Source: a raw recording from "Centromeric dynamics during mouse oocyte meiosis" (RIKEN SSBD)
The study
A collection of confocal time-lapses of mouse oocytes in meiosis, made to follow SUMO, PIAS ligases, Sgo2 and PP2A at centromeres, and centromeric cohesion.

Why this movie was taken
It is one of several recordings of oocytes expressing an mEGFP-tagged PIAS protein, here PIAS3; others show PIAS1. No drug or other treatment is stated. Left panel: fluorescence, a maximum projection of 17 planes 1.5 µm apart, so depth is lost and overlapping signals cannot be separated. Green is mEGFP-PIAS3; magenta is not named for this set and is probably H2B-mCherry (chromosomes). Right panel: transmitted light, middle plane only. 220 frames, about 3.03 min apart, 0 to 663.3 min; the meiotic stage at time 0 is not recorded. 0.166 µm per pixel, each panel 43 µm wide. Whole-field jumps are probably the microscope re-centring on the chromosomes. Images are smoothed, gamma 0.8, with one fixed contrast per channel for this movie, so a weak channel may show mostly background; bleaching is uncorrected. The movie was not chosen for what it shows and may be uneventful.

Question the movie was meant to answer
Where is mEGFP-PIAS3 in the oocyte, relative to the chromosomes, and does its location or level change over time?

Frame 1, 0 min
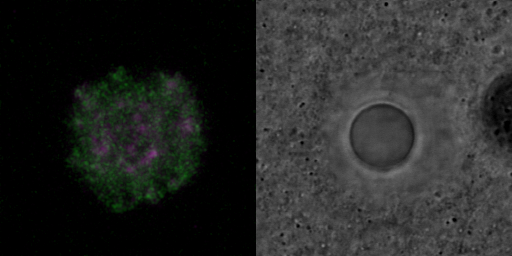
This mouse oocyte is still in prophase I arrest, or only just released from it: the nucleus (germinal vesicle) is intact, and PIAS3 is concentrated inside it. In transmitted light, a smooth, round nucleolus about 11 µm wide sits in a clear nucleoplasm, which excludes the granular, organelle-rich cytoplasm. mEGFP-PIAS3 fills a region about 23 µm across that matches this nucleus, while the cytoplasm is almost dark, so the protein is being imported and retained. The presumed H2B signal forms scattered patches, as expected for chromatin not yet condensed into separate bivalents. PIAS3 is finely grainy with no clear enrichment on those patches, though the projection hides whether it is excluded from the nucleolus. The lobed nuclear outline may mean the envelope is already undulating before breakdown, but one frame cannot show that.

In oocytes generally, Cdk1 activation dissolves the envelope, chromosomes condense, a spindle aligns the bivalents, and separase cleaves arm cohesin at anaphase I while Sgo2–PP2A protects centromeric cohesin. PIAS proteins are SUMO E3 ligases, which help attach SUMO to chromatin and centromere proteins. The test here is whether PIAS3 stays with the chromosomes or centromeres, or simply disperses, once its nuclear compartment is lost.

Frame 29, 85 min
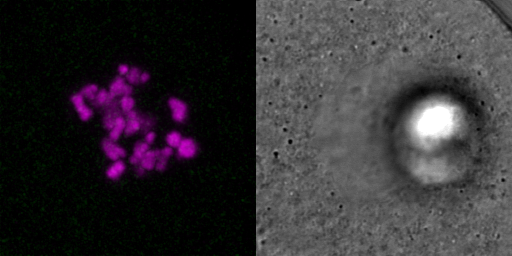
The oocyte has broken down its germinal vesicle and entered prometaphase I, and its nuclear PIAS3 pool has drained away within about ten minutes. Chromatin was condensing by 36–42 min, partly as a rim around the still intact nucleolus. PIAS3 fell only slightly until 36 min, then lost more than three quarters of its nuclear signal between 39 and 48 min, leaving weak signal over chromatin and, at 42 min, a few bright foci near the nuclear edge. The nuclear boundary and nucleolus were both still visible at 48 min, so the envelope probably became leaky before it came apart, though active export is possible. The nucleolus faded abruptly at 51 min and was a small remnant by 58 min; by 85 min individual compact bivalents are separable.

Escape into a cytoplasm probably about 30 times larger could by itself dilute PIAS3 to near background, so degradation need not be invoked, and a small centromeric pool could go undetected. Presumed H2B brightened, probably through compaction plus continued expression. The large refractile sphere is probably an injection oil droplet.

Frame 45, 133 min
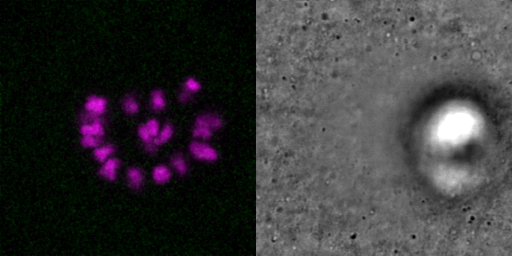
The oocyte is organising its bivalents into an early prometaphase I arrangement. At 85 min only some bivalents were separable. The crowded mass then opened quickly, and by 118 min most sat in an incomplete ring roughly 20 µm across around a small central group. From then to 133 min, individual bivalents made only small adjustments.

In mouse oocytes generally, microtubules first form an apolar ball, and chromosomes move along its surface to the future spindle equator as a "prometaphase belt" before the spindle elongates and aligns them (PMC12457643). The same process is probably at work here, though microtubules are unlabelled. The central group may lie above or below the ring rather than inside it, since depth is collapsed. The surrounding smooth, granule-poor cytoplasm fits a spindle-forming zone.

PIAS3 shows no detectable enrichment on the newly isolated bivalents beyond a faint excess that leakage of the H2B signal could explain. Meanwhile the diffuse cytoplasmic signal roughly doubles from 85 to 133 min. The nuclear pool had finished dispersing earlier, so continued synthesis and maturation of the tagged protein is the likelier cause. A large chromosomal pool is unlikely, but a small centromeric one is not excluded.

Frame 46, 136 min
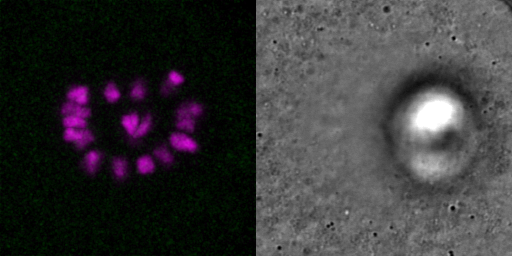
The oocyte is holding its early prometaphase ring. Bivalents, oil droplet and nearby granules all shift together by about 3.5 µm, so the apparent jump is a re-centring of the field or movement of the whole cell, not chromosome transport.

Within the ring, most bivalents keep their neighbours and spacing. One on the crowded side moved nearly 1 µm toward the adjacent cluster, leaving a wider gap behind it, and the central group looks slightly tighter. These small, uncoordinated shifts fit bivalents being jostled by local microtubule and motor forces, with no net congression onto a plate yet. Stable bipolar attachment generally comes hours later in mouse oocytes, but attachments cannot be seen here. Rotation of a bivalent in depth could also give these apparent changes in projection.

PIAS3 remains faint and diffuse in the cytoplasm, with no recruitment to the bivalents, so holding this arrangement needs no visible chromosomal accumulation of the tagged protein.

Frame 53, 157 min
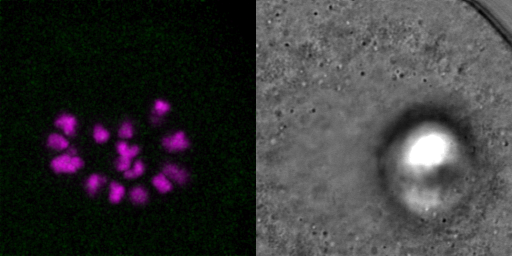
The oocyte is still in early prometaphase I: its ring stays about 23 µm wide while bivalents rearrange inside it. Between 145 and 151 min the compact central group lengthened from roughly 4.5 to 6 µm and stayed lobed. No ring bivalent visibly joined it, so overlapping central bivalents probably separated or tilted, which projection cannot distinguish. Two bivalents on the open side moved 1–1.5 µm toward this group, and the crowded cluster loosened into fewer, more distinct bodies. Local microtubule and motor forces probably drive these movements, but there is no plate and no clear spindle axis. The larger displacement, 5–7 µm, is shared with the oil droplet and is not congression.

PIAS3 is still not enriched on bivalents. Its diffuse cytoplasmic signal keeps rising slowly and falls to nothing beyond the oocyte edge, now in view, so it comes from the cell rather than from camera background. A signal that grows over hours fits dilute PIAS3 still being made better than constant autofluorescence.

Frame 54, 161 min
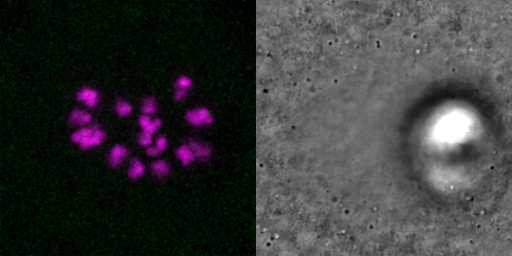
The oocyte is still holding its early prometaphase I ring, with no net congression of bivalents in these three minutes. Nearly all bivalents keep their neighbours and spacing after a shared displacement of about 5.5 µm. The oil droplet and surrounding granules make nearly the same shift, so this is mostly field re-centring or whole-cell movement, not chromosome transport.

What remains is local jostling of up to about 1 µm. At the open end of the ring, one bivalent now shows two more equal lobes where one was faint, and a neighbouring close pair lies more side by side. Both changes fit bivalents tilting or swinging under uneven microtubule and motor forces, though movement in depth could look the same. The elongated central group keeps its lobed shape, so its lengthening by 151 min was not a brief fluctuation.

PIAS3 still shows only faint, diffuse signal, with no enrichment on bivalents.

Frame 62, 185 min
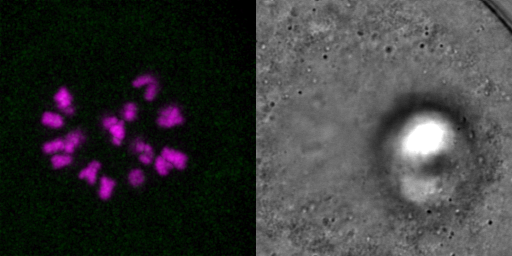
The oocyte remains in prometaphase I, but its bivalents are resorting faster: the central group has broken up while the ring opened outward. The lobed column held together until 176 min. By 182 min it had parted into two bodies, which kept separating until their centres were roughly 5–6 µm apart. A small bivalent beside the column closed in and now overlaps the nearer half, though the two could lie at different depths.

The ring kept its roughly 24 µm width but lengthened from about 17 to 21 µm across it, so bivalents are spreading rather than congressing. The crowded side loosened into more distinct bodies, and the bivalent at the ring's open end unfolded from a compact two-lobed shape to a clear V. Its arms may be turning flat to the view or being pulled apart. Growth of the unlabelled microtubule ball probably drives the spreading, although rotation of the whole array could also contribute.

PIAS3 shows no visible recruitment during this rearrangement; its faint cytoplasmic signal again drops beyond the oocyte edge.

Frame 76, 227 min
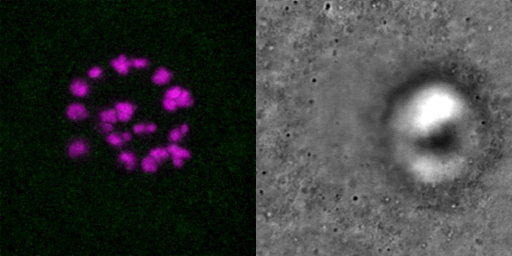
The oocyte is spacing its bivalents out into a rounder prometaphase ring, still without a plate. The open end closed mainly between 206 and 221 min, when the crowded bivalents on one flank strung out singly and the V-shaped one opened into an arch along the ring, then flattened into a short bar. From 200 min one part of the central group moved outward, closing from about 6 to 2–3 µm from a ring bivalent, and it now overlaps it. Others remain inside, and one gap persists.

The outline is now about 21 by 20 µm, so the earlier spreading did not continue; the array mostly evened out. About three hours after envelope breakdown, this fits the prometaphase belt known from mouse oocytes, perhaps seen nearly end-on. However, bivalents covering a spherical microtubule mass would also project as a ring with some inside.

PIAS3 remains faint and diffuse, with no visible recruitment even to well-isolated bivalents.

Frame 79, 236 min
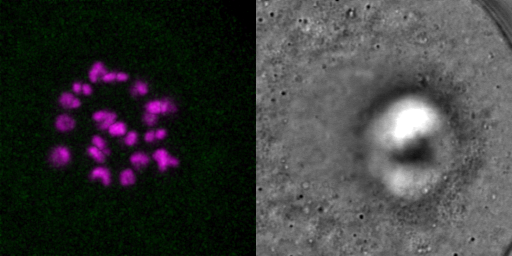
The oocyte remains in prometaphase I: its bivalents keep turning and separating locally, but the belt-like ring neither collapses nor forms a plate. The crowded flank thinned further, as two touching bivalents parted to about 3.5–4 µm between centres and their neighbour moved outward by about 1 µm. Inside, two close bodies drew together by 230 min, then reappeared strung diagonally toward a small bivalent. They may have swung around each other or passed at different depths, so their identities are uncertain.

Several ring bivalents now show two clear lobes. One lost this form at 230–233 min before regaining it, which fits turning better than steady stretching. The lobes could be homologues still joined by chiasmata and tugged by unstable kinetochore attachments, but microtubules are unlabelled and the lobes share no obvious axis.

PIAS3 still shows no visible chromosomal enrichment. Its faint signal again drops outside the oocyte, supporting a dilute cytoplasmic pool without ruling out autofluorescence.

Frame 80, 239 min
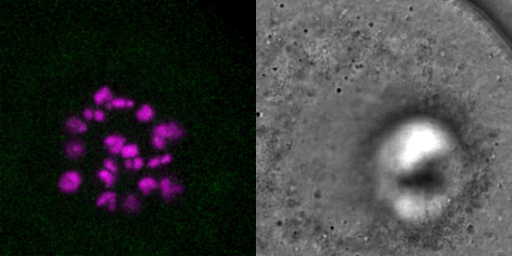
The oocyte remains in prometaphase I, with no net congression of bivalents in these three minutes. The belt-like ring keeps its neighbours and its width of about 21–22 µm. A displacement of roughly 4.5 µm is shared with the oil droplet and the oocyte edge, so it is mostly field re-centring or whole-cell movement.

Beyond that shift, bivalents move by less than about 1 µm. A small inner bivalent now shows two clear lobes and lies slightly closer to its central neighbour, probably because it turned. Two ring bivalents dimmed markedly while others became brighter or sharper. This mixed change argues against general bleaching or decondensation; it more likely reflects position in depth relative to the imaged planes, through bivalent movement, tilting of the array or refocusing.

PIAS3 stays faint and diffuse across the cytoplasm, with no visible enrichment on even the isolated, two-lobed bivalents.

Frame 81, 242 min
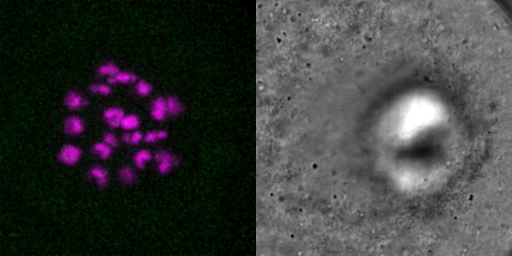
The oocyte remains in prometaphase I, with its belt-like ring of about 21 µm and inner bivalents keeping their order and no plate forming. The common displacement of about 4.4 µm is shared with the oil droplet and oocyte edge, so it is not congression.

Beyond it, bivalents at one end of the ring slid sideways by roughly 1 µm while some at the opposite end slid the other way, and the flanks barely moved. This is not simple in-plane rotation of the whole array; slight twisting or tilting of the unlabelled microtubule mass, or local motor forces, could produce it.

One ring bivalent that was dim at 239 min has recovered and its neighbour is brighter, though another stays faint. This recovery supports the depth explanation over bleaching or decondensation. A two-lobed ring bivalent now looks like a single bar, probably by turning.

PIAS3 stays faint and diffuse, with no visible enrichment on bivalents.

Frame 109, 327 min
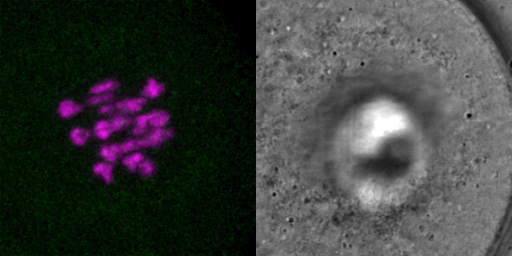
The oocyte has left the prometaphase ring and is giving its bivalents a shared axis, probably because its microtubule ball is becoming a bipolar spindle. The ring was still recognisable at 257 min, began breaking up on one flank by 270 min, and was lost by 285 min as bivalents crossed its interior. By 300 min many formed bars in nearly parallel rows, and by 327 min these rows were longer and closer together.

Such common stretching fits homologous kinetochores being pulled toward opposite poles while chiasmata resist, as spindle elongation does in mouse oocytes generally (PMC12457643). Some long bars probably contain several overlapping bivalents, and tilting of the array from end-on toward side view could also expose their long axes. Alignment is incomplete: the array still spans about 18 µm along the rows, with two rounded bivalents apart on one flank, so there is no plate or anaphase separation.

PIAS3 shows no clear enrichment on bivalents as this order emerges. Its diffuse cytoplasmic signal continues to climb, by about a third since 242 min, while presumed H2B stays steady, so the rise is probably added protein rather than an optical change.

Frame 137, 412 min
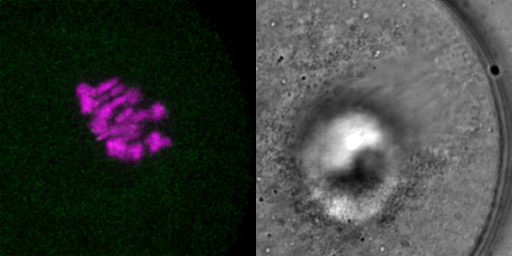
The oocyte is gathering its bivalents onto a broad, forming metaphase I plate, while one bivalent makes a poleward-looking excursion. The outlying bivalents closed in, and the array's extent along the bivalents' shared axis fell from about 16 µm at 354 min to 11 µm by 412 min. A single bivalent began to leave the mass at 373 min, stood 5–6 µm outside it at 382 min, roughly along that axis, and was back against it by 391 min. Loss of a faulty kinetochore attachment followed by recapture would explain this brief trip, but attachments are unseen.

Chromosomes also drifted about 7 µm relative to the oil droplet, and a smooth, faintly streaked, organelle-poor zone now extends along the bivalent axis toward the cortex. This fits a bipolar spindle, perhaps starting to migrate, but chromosomes are only about 2–3 µm nearer the visible edge, so droplet displacement contributes.

PIAS3 stays diffuse, without clear chromosomal enrichment, and no homologues have separated.

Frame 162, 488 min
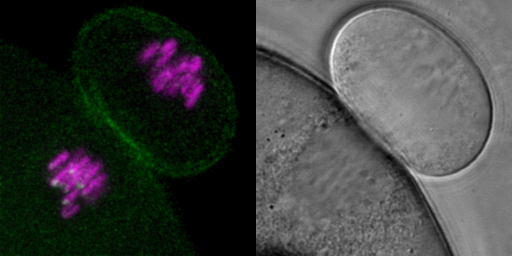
The oocyte is completing its first meiotic division: it has separated its homologues and pushed out a large first polar body, roughly 30 by 20 µm. The bivalents tightened into a plate by about 448 min while the organelle-poor spindle zone reached the cortex. The chromosomes also moved about 5 µm closer to that cortex, supporting spindle migration, generally actin-driven in mouse oocytes. At 476 min the plate widened and the cortex began to bulge; by 479 min two sets were 16 µm apart, and by 488 min 24 µm. Separase cutting arm cohesin is the presumed trigger.

PIAS3 foci appear on the chromosomes before anaphase: a few weak ones stand out on the plate from about 448 min. They brighten through anaphase on the oocyte's set. The polar body's set carries a few fainter ones at 482–485 min, which have almost gone by 488 min. Centromeric placement is possible but unmarked. The polar body's cytoplasm also loses nearly half its diffuse signal after 479 min while the oocyte's holds steady, so a local shortage of PIAS3 may explain the difference. Signal also lines the polar body and its boundary, perhaps cortical PIAS3 or autofluorescence from crowded organelles.

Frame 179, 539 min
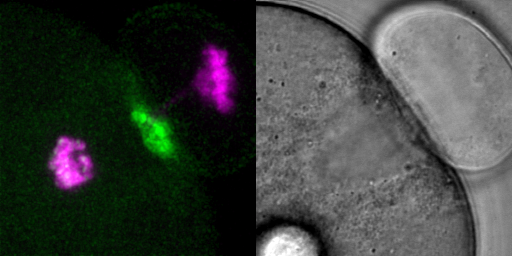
The oocyte is in telophase I, narrowing the bridge to its polar body, and the brightest PIAS3 signal now sits there. An open loop about 8 µm long at 497 min narrowed to two spots 4–5 µm apart by 521–530 min, as a constricting ring seen edge-on would, then became a broader, filled mass by 539 min. PIAS3 may bind midzone or ring proteins, or overexpressed protein may collect there.

The two cells' PIAS3 levels diverge. The polar body's cytoplasm darkens to near background by about 515 min and its chromosomes lose their last faint foci by about 500 min, although their H2B brightens. The oocyte's cytoplasm does not darken, and its chromosomal PIAS3 increases. This argues against bleaching; degradation in the polar body, loss through the bridge or binding at it are possible. In mouse oocytes the midbody is known to help retain new proteins in the egg (PMC10602078).

Meanwhile the oocyte's chromosomes merge from separate bars into a compact clump without forming a visible nucleus, as expected when meiosis II follows directly. From about 530 min the polar body's set sends a faint H2B strand toward the bridge, possibly trailing chromatin, though no matching strand is visible on the oocyte side.

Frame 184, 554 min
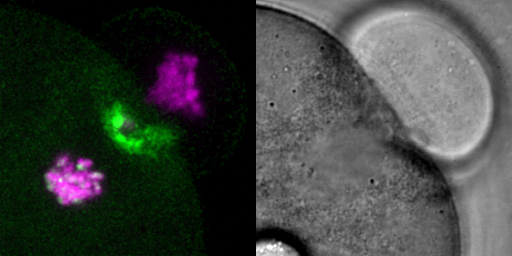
The oocyte is probably entering prometaphase II without rebuilding a nucleus. From 545 min its compact chromosome clump loosened and broadened from about 8 to 10 µm, and by 554 min separate knobs, probably individual dyads, project from it. PIAS3 foci are now clearer and more numerous, and the total PIAS3 on these chromosomes has nearly doubled since 539 min while the cytoplasm barely changed, so the protein is probably being recruited rather than only becoming easier to resolve. Several foci lie near the knobs' ends. Mouse chromosomes are telocentric, so this would fit centromeres, but no centromere marker confirms it.

The polar body's chromosomes still lack visible PIAS3. They spread and dimmed, perhaps through decondensation or by turning face-on in depth, and now lie closer to the bridge.

At the bridge, PIAS3 opened from a filled mass into a cup or ring, which weakens the reading at 539 min of a compacting structure; remodelling or tilting midzone material is also possible. A rounder patch emerges beside it along the boundary. The strand shortened from 545 min, leaving a faint presumed H2B patch in the cup. Trailing chromatin may have broken or retracted there, but abscission cannot be judged.

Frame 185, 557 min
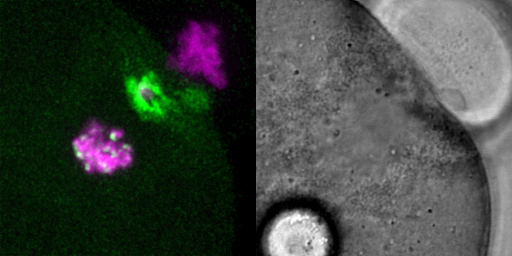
The oocyte's meiosis II chromosomes remain a loosened group about 10 µm wide with no nucleus, while the PIAS3 structure at the bridge has closed around the chromatin patch. The roughly 7 µm displacement is shared with the oil droplet and polar body, so it is mostly not chromosome transport.

PIAS3 foci stay on these chromosomes. On one projecting knob, probably a dyad, PIAS3 caps a single end in both frames, which strengthens the centromere reading, though overlap hides most other dyads. The polar body's set still shows no foci.

At the bridge, the cup became an uneven ring about 7–8 µm across around the presumed H2B patch, and its brightest spot was lost. The weaker patch beside it now coincides with a round, vesicle-like body at the polar body's edge, so it is probably not bridge material. Tilting of one ring-like structure could give the cup-to-ring change in three minutes; midzone remodelling could too. The persistent patch favours trapped chromatin over a passing overlap, but abscission remains undecided.

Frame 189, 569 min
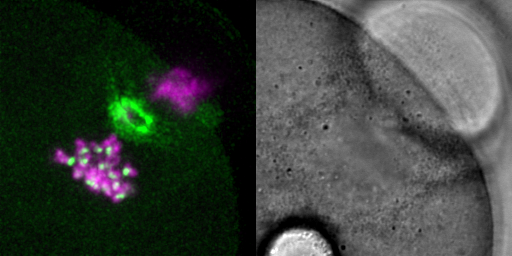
The oocyte is dispersing its meiosis II chromosomes, as expected in prometaphase II: the group lengthened from about 11 to 15 µm, fastest after 563 min, and separate dyads now stand out. PIAS3 sharpened into a dozen or more foci that keep brightening. On two protruding dyads, PIAS3 sits at the end facing the group while the arms point outward, as expected if microtubules hold centromeres inward and push arms out. This strengthens the centromere reading. Spreading makes foci easier to resolve, but the summed chromosomal PIAS3 also rises while the cytoplasm stays level, so recruitment probably continues.

The polar body's set has no visible PIAS3 foci and looks dimmer and smoother, through decondensation or defocus.

At the bridge, PIAS3 resolved into a continuous oval ring about 8 µm long with an open centre, so it is not simply constricting. The presumed H2B patch inside faded, weakening the case for stably trapped chromatin. The round body at the polar body's edge is lost from the transmitted-light plane while its weak signal remains.

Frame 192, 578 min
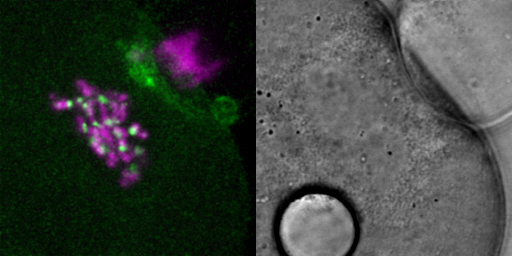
The oocyte is spreading its meiosis II chromosomes along one axis, as early prometaphase II would do: the group lengthens steadily from about 15 to 20 µm, and gaps open between dyads. Growing spindle microtubules probably push and sort them, but tilting of the array could add apparent length.

PIAS3 foci persist on the separating dyads and are at their brightest around 572 min. The two protruding dyads keep PIAS3 on their inward ends and arms outward as the group reshapes, which strengthens the centromere reading. The polar body's chromatin still shows no foci.

At the bridge, the PIAS3 ring flattens into a closed bar by 575 min, as a tilting or collapsing ring would, then becomes dim patches with one bright spot and a small presumed H2B patch. The focal plane shifts at that last step, so the dimming need not be PIAS3 loss. Oocyte and polar body membranes now lie side by side in focus, but a bridge at another depth remains possible. The round body at the polar body's edge, about 4 µm wide, reappears with a rim of signal, confirming that it is separate from the bridge.

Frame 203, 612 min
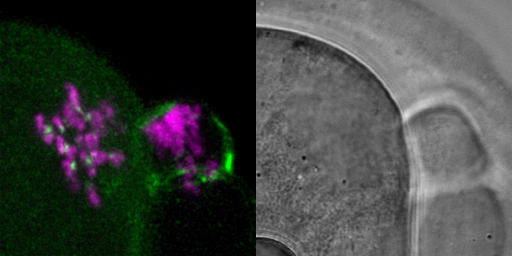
The oocyte is still in prometaphase II: it stretches its dyads from about 20 µm to nearly 30 µm by 597 min, then regathers them to about 21 µm by 612 min, with no plate. One dyad accounts for much of this. It stands apart with PIAS3 at its inward end and arms outward, then closes in after 600 min. Recapture by the unlabelled spindle is likely, though tilting would also shorten the projection. That orientation again favours centromeric PIAS3. Foci look smaller and dimmer by 612 min although the dyads' H2B is about as bright as at 578 min and cytoplasmic PIAS3 keeps rising slowly; redistribution of PIAS3 away from chromosomes and changing depth are both possible.

In the polar body, a PIAS3-lined partition develops from a curved line at 591 min to a bright boundary at 606 min between two lobes. The polar body is probably dividing or fragmenting, unless adjoining lobes are simply turning into view. Its chromatin resolves into separate bodies near this boundary, weakening the earlier decondensation reading. Cortical signal prevents assigning foci there. The bridge ring has not reappeared.

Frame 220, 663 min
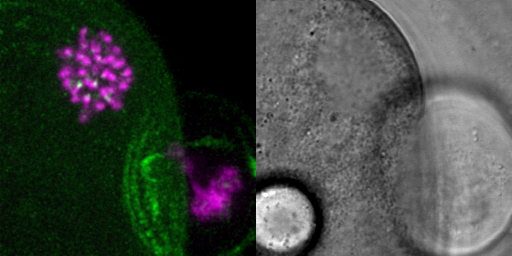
The oocyte has gathered its meiosis II dyads into a compact, rounded array and holds it to the end, with no sister separation. The array shrank from about 21 µm to 15 µm by 630 min, then stayed roughly 12–13 by 14–16 µm in a rounded organelle-poor zone. At 633–639 min many dyads point their arms outward with PIAS3 at inner ends around an open centre, as a plate seen face-on would look, although a prometaphase ball could project similarly; metaphase II arrest is expected but unproven.

PIAS3 foci brighten again to 633 min, so part of the 612-min dimming was probably depth. They then lose over a third of their brightness by 663 min while H2B and cytoplasmic signal hold, so PIAS3 is probably leaving the dyads, although tilt remains possible.

The polar body's scattered chromosomes gathered into one knobby clump, without clear PIAS3 foci. The clump lies in one lobe, favouring folding or fragmentation over chromosome-segregating division.

A PIAS3-lined loop at the boundary, seen from 621 min, became nested arcs as the polar body overlapped the oocyte: probably folded membranes, perhaps including bridge remnant. By 654 min a faint H2B strand reaches this boundary, reviving the trapped-chromatin reading; abscission remains undecided.

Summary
The oocyte completes meiosis I and enters meiosis II without visibly rebuilding a nucleus. At 0 min an intact germinal vesicle concentrates PIAS3. Most nuclear PIAS3 is lost between 39 and 51 min, just as the nucleus breaks down. Bivalents form a prometaphase ring from 118 min, then rearrange for hours without net congression. Bars appear in parallel rows by 300 min and a plate forms by about 448 min, presumably as an unlabelled microtubule ball becomes bipolar and pulls homologues against their chiasmata.

The organelle-poor spindle zone reaches the cortex by 463 min. Homologues separate between about 476 and 488 min, presumably after separase cuts arm cohesin, and a large polar body forms. The bridge narrows until about 530 min, but its final severing is never established. The oocyte's chromosomes compact, then loosen from 545 min, stretch to nearly 30 µm by 597 min, and regather. From 630 min they hold a compact array, possibly a metaphase II plate seen face-on, with no anaphase II.

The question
Largely answered for this oocyte. PIAS3 is nuclear at 0 min and diffuse in the cytoplasm through prometaphase I, with no clear enrichment on bivalents beyond possible leakage of the H2B signal. Weak foci appear on the metaphase I plate from about 448 min, brighten on the oocyte's chromosomes through anaphase and telophase, and peak near 572 min. Foci mark single, inward ends of protruding dyads at 557–600 min, supporting a centromeric position, but no centromere marker confirms it. They weaken again from 633 to 663 min. PIAS3 also lines the bridge and polar body boundary.

Level changes too. The oocyte's cytoplasmic signal rises several-fold from 60 min to about 630 min while presumed H2B on chromosomes changes much less, probably through continued expression; bleaching cannot cause a rise. Absolute amounts remain unknown. In a second mEGFP-PIAS3 oocyte the nuclear pool was also lost over about 15 min at breakdown, but with no anaphase by 663 min no comparable bright foci appeared. A third kept its nucleus, and PIAS3 stayed in it.

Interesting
1. After anaphase I the two chromosome sets diverge. The polar body's set shows a few faint foci at 482–485 min, then loses them as its cytoplasm darkens to near background by 515 min, while the oocyte's foci brighten. The difference is well supported; limited PIAS3 supply, degradation or different regulation could cause it. Test with endogenous PIAS3 and centromere staining in both sets, and photobleaching across the bridge.

2. PIAS3 forms a bridge-associated ring around presumed chromatin (551–572 min), with an H2B strand reaching the boundary late. Mouse oocyte midbodies have a ring with a transient cap in early telophase I (PMC10602078), so midbody material is plausible; trapped chromatin is another possibility. The structure is certain; its identity is weakly supported, and overexpression could create it. Test with tubulin, membrane and midbody markers, SUMO staining, a lower dose and mEGFP alone.

3. The final array often resolves into more than 20 dot-like bodies, although a mouse oocyte normally has 20 dyads. End-on views of splayed sister arms are likely; premature sister separation is possible. Confidence is low in projection. Test with centromere counts in image stacks and chromosome spreads.

